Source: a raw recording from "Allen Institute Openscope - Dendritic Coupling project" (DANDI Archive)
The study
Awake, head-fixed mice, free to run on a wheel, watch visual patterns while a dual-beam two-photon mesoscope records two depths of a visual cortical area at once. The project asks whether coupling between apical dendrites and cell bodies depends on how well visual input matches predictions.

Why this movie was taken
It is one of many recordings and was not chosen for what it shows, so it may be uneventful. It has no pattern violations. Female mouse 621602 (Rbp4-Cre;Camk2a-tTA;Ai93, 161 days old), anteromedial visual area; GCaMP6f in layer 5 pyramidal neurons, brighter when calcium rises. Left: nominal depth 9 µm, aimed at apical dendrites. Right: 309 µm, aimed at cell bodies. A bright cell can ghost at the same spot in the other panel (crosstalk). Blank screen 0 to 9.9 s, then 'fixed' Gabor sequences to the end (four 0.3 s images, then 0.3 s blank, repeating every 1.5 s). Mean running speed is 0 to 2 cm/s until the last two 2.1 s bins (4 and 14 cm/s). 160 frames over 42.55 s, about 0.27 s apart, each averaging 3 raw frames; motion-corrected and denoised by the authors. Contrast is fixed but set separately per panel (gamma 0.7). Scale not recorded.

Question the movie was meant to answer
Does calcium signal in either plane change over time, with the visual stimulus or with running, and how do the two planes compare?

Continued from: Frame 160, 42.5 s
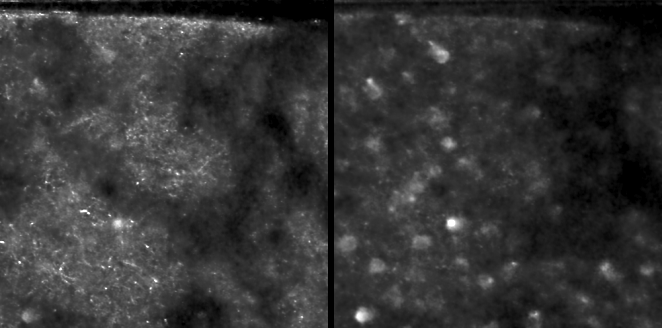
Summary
Layer 5 pyramidal neurons combine feedback reaching their superficial tufts with input nearer the soma. Spikes or dendritic electrical events let calcium in, and GCaMP6f reports the rise and its clearance. During the blank screen only a few somata and short superficial processes rose. Sequence onset at 9.9 s brought no common response, but deep-plane events then became about four times more frequent, always as staggered bursts. Somata and superficial patches rose together at 13.1 and 15.5 s. Another neuron burst at 16.9 s with superficial processes, then at 19.5 s without them. A forked group of branches flared at 18.7 and 26.8 s, each time with a deep patch beneath it. The cell brightest at 0.0 s burst repeatedly (24.1, 26.5, 29.7 and 39.6 s). An edge neuron burst at 31.6 and 40.7 s with the same short superficial process. Several somata rose together at 36.4 s, and somata with superficial processes at 39.6 s as running began.

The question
Partly answered. Calcium changes in both planes as transients in single somata and processes. New deep events began at about 0.6 per second in the blank and 2.8 per second during Gabors while the mouse was still; separate superficial events rose less clearly (about 1.2 to 1.7). One transition cannot separate visual drive from arousal, no soma responds on every repeat, and event onsets show no reliable preference for a point in the sequence. The final running period was the busiest in both planes (4.8 and 3.5 per second), but it is short and overlaps the Gabors. Round superficial twins are probably crosstalk. Some processes that are not ghosts rise repeatedly with one deep cell, which suggests coupling but does not trace a tuft to its soma.

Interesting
1. Groups of superficial processes recur with the same deep cell: the fork with its patch (18.7, 26.8 s), one process with the edge neuron (31.6, 40.7 s), and a third group with a soma beneath (38.0, 41.2 s). Each match was better than nearly all time-shifted comparisons. In layer 5 of primary visual cortex, almost all tuft events are also seen in the soma, while about 40% of somatic events fade before the tuft (PMC6974354), which also fits bursts without branches. Confidence is moderate, with only two events each. Tracing through a z-stack, sparse labelling and longer recordings would test it.

2. Deep activity rises when Gabors replace the blank, without locking to each repeat. It could be visual drive or a change in internal state. The rise is clear here, but a matching recording from another resting mouse showed none. Many alternating blank and Gabor blocks with pupil tracking would separate these.

3. One soma bursts repeatedly and stays bright for seconds while many neighbours return toward baseline within about a second. It could be intrinsically bursting, strongly driven, or slow to clear calcium through high indicator load or poor health. The difference is clear, its cause uncertain. Targeted electrical recording with imaging, and repeat imaging on later days, would separate these.

